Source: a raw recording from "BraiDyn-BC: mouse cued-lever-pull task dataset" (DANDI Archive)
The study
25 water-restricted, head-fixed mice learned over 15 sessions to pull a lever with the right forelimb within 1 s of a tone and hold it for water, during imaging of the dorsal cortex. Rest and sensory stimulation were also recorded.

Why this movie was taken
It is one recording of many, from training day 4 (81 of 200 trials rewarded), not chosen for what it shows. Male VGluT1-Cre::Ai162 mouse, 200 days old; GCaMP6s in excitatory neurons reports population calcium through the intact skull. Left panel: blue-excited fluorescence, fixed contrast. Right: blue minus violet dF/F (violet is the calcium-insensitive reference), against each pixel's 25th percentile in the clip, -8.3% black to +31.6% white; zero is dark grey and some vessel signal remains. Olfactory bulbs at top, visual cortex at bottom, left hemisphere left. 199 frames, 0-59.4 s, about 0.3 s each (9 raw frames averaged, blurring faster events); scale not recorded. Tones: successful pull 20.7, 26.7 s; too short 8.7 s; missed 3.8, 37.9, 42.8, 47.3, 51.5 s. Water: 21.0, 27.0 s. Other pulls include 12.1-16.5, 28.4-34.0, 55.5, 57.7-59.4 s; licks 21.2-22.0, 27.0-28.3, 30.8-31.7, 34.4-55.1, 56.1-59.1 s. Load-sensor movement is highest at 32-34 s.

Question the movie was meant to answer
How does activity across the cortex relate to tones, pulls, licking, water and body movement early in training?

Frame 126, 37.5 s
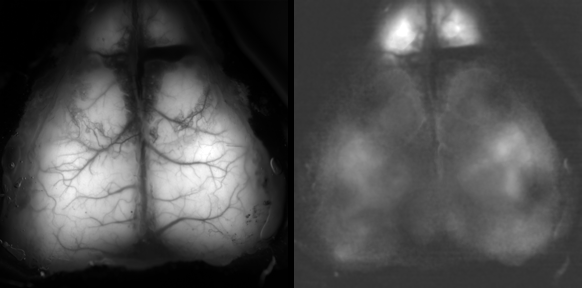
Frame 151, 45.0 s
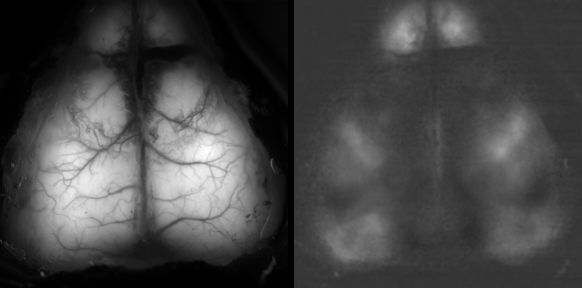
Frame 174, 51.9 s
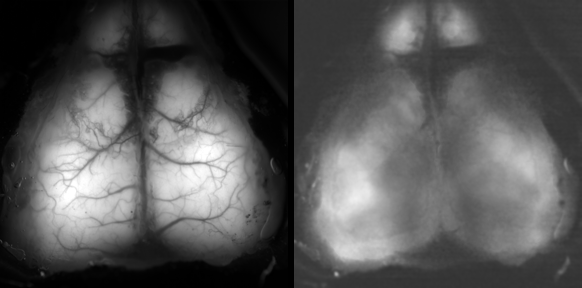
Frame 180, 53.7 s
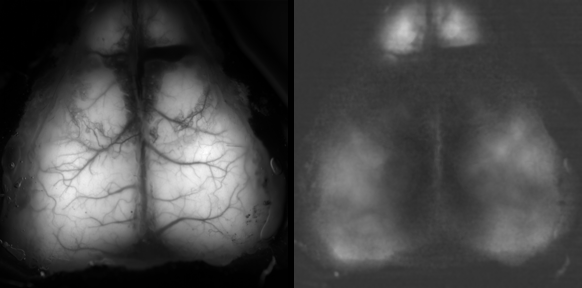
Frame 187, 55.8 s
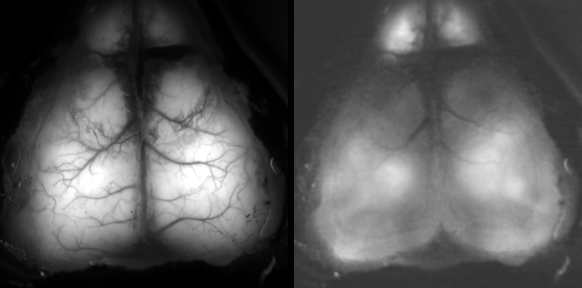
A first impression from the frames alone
The 20 s of listed licking without water may partly be forepaw contact with the spout, and it covers four missed tones in a row. Given: licks are listed almost continuously from 34.4 to 55.1 s, no water comes after 27.0 s, and the tones at 37.9, 42.8, 47.3 and 51.5 s are all missed with no pull. Seen: the sustained focus lies at probable forelimb cortex, with weaker spread toward mouth cortex, and nearly collapses at 49.2 s although licks are still listed. By contrast, lateral face cortex was strong at 31.5 s during licking. Inference: if the sensor detects contact, a left paw resting on the spout could produce long false lick records and right forelimb activity together. It could also reflect a perseverative reward-seeking state that competes with lever use. Several notes considered paw contact as a cortical input but did not question the lick record.

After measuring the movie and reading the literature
Long dry licking record: tongue or paw unresolved
During one 20-second run of recorded licks without water, in which the mouse ignored four tones, activity was strongest in probable forelimb cortex, more so on the right, but this cannot show whether the tongue or a paw was touching the spout.

What touched the spout cannot be decided here: the lick waveform and the paw and tongue video were not available. What follows is one bout in one movie.

The mouse earns water at 21 and 27 s, moves hard at 32-34 s, then by the record licks for 20 s without water while four tones pass without a pull. A compact focus at probable forelimb cortex outlasts the movement burst: 14.6% on the right and 10.2% on the left at 36-48.6 s, above lateral face (8.7, 6.7) and trunk (6.1, 4.6). The right excess holds in 94-97% of frames and exceeds any 20 s stretch of two rest clips. It is in uncorrected blue fluorescence and the image does not drift, so averaging nine raw frames or the correction did not create it. Averaging does hide lick rhythm, and the one-minute excerpt hides what happens over the session. The observation is confirmed.

The step to paw contact is not earned. The focus rises from about 31 s, before the bout, with pulls and body movement. Forelimb above face is the rule in other mice's licking, 9 of 10 bouts, and holds in this mouse's watered licks at 21 and 27 s; the strong face at 31 s is the exception. The collapse at 49.5 s takes forelimb, face and trunk together, so it speaks against tongue as much as paw.

Against my reading, the lasting right excess is unusual: 0 of 3 other task movies show it, so ordinary licking alone does not explain it. A left paw gripping its rest would, but so would a left paw on the spout. The excess is gone in the next lick bout at 56-59 s. I put paw contact at about one in five.

The missed tones are partly built in. A tone comes 3-4 s after the last trial, delayed by pulls, so a mouse that stops pulling collects misses every 4.2-4.9 s. Over 23 tones in four task clips, one of ten was rewarded with licks on and eight of thirteen with licks off; within clips p=0.08. Competition is possible, not shown.

False licks on electrical sensors are known (PMC11258538). What remains is practical: the released lick channel and forepaw, tongue and spout keypoints could settle it.

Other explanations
1. Left forepaw repeatedly touching the spout makes part of the lick record (about 20%). For: electrical contact sensor, no paw-rejection check in the passages read; the right excess is specific to this bout. Against: focus precedes the bout; forelimb above face is the rule in other bouts. The 49.5 s dip with licks still listed hits face as well as forelimb, so it favours neither. The released lick_rate counts rising edges with a 0.5 s kernel, so a still paw would give one event; the listing may instead come from the binary channel, so this does not settle it.
2. Low-resistance electrical path, such as wet spout (about 10%); known fault (PMC11258538). Against: contacts stop and restart at 55.1-56.1 s. Not testable here.
3. Blood-flow residue or processing (under 5% for the focus): the asymmetry is in uncorrected blue. The midline sinus line is residue (implied violet about +4).
4. Licking competes with pulling: miss/hit 9/1 with licks on, 5/8 off (23 tones, 4 movies), Fisher p=0.03, but within-movie permutation p=0.08, and one of ten succeeded. Not shown. The run of misses is partly built in: tones come 3-4 s after each trial and a pull delays them, so no pulling gives a tone every 4.2-4.9 s.

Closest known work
Nearest opened: PMC11258538 (passages read), which says electrical lickometers can give false licks through low-resistance paths and recesses the spout so only the tongue reaches it. Same class of doubt; it is a freely moving device paper with no cortical imaging. Left as new: only one suggestive episode with imaging, cause untested.
PMC12307678 (opened in part): same rig; no sensor-versus-paw test in the parts read.
PMC10112549 (passages read): capacitive lick number and duration; no head-fixed paw contact found.
PMC7332290 (passages read): head-fixed mesoscale GCaMP with touch-sensor spout and a forelimb-area region in its analysis; no false paw-lick test found.
PMC11016285 (passages read): disengaged states tied to arousal and movement; there disengagement means no response licks, here licks are recorded and pulls are missing.
PMC7758730 (abstract only): cortical state and engagement. PMC4432675 (abstract only): perseverative licking in DAT knockout mice.

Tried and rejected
Locating left forelimb cortex from right-forelimb pulls failed: maps were bilateral with inconsistent left-right differences across 6 movies, so 'forelimb' rests on position alone. Lick regression maps were confounded by pulls and differed between mice. Tone-triggered change: falls at 37.9 and 42.8 s, mixed at 47.3 s, broad rise at 51.5 s; no consistent response. Mouse 73 showed no reliable forelimb rise with licks (+1.4, p=0.46), against a general lick-forelimb link. Tongue rhythm (several Hz) cannot be seen at 0.3 s per frame. In this mouse's own rest clips there were almost no licks, so they test asymmetry, not licking.

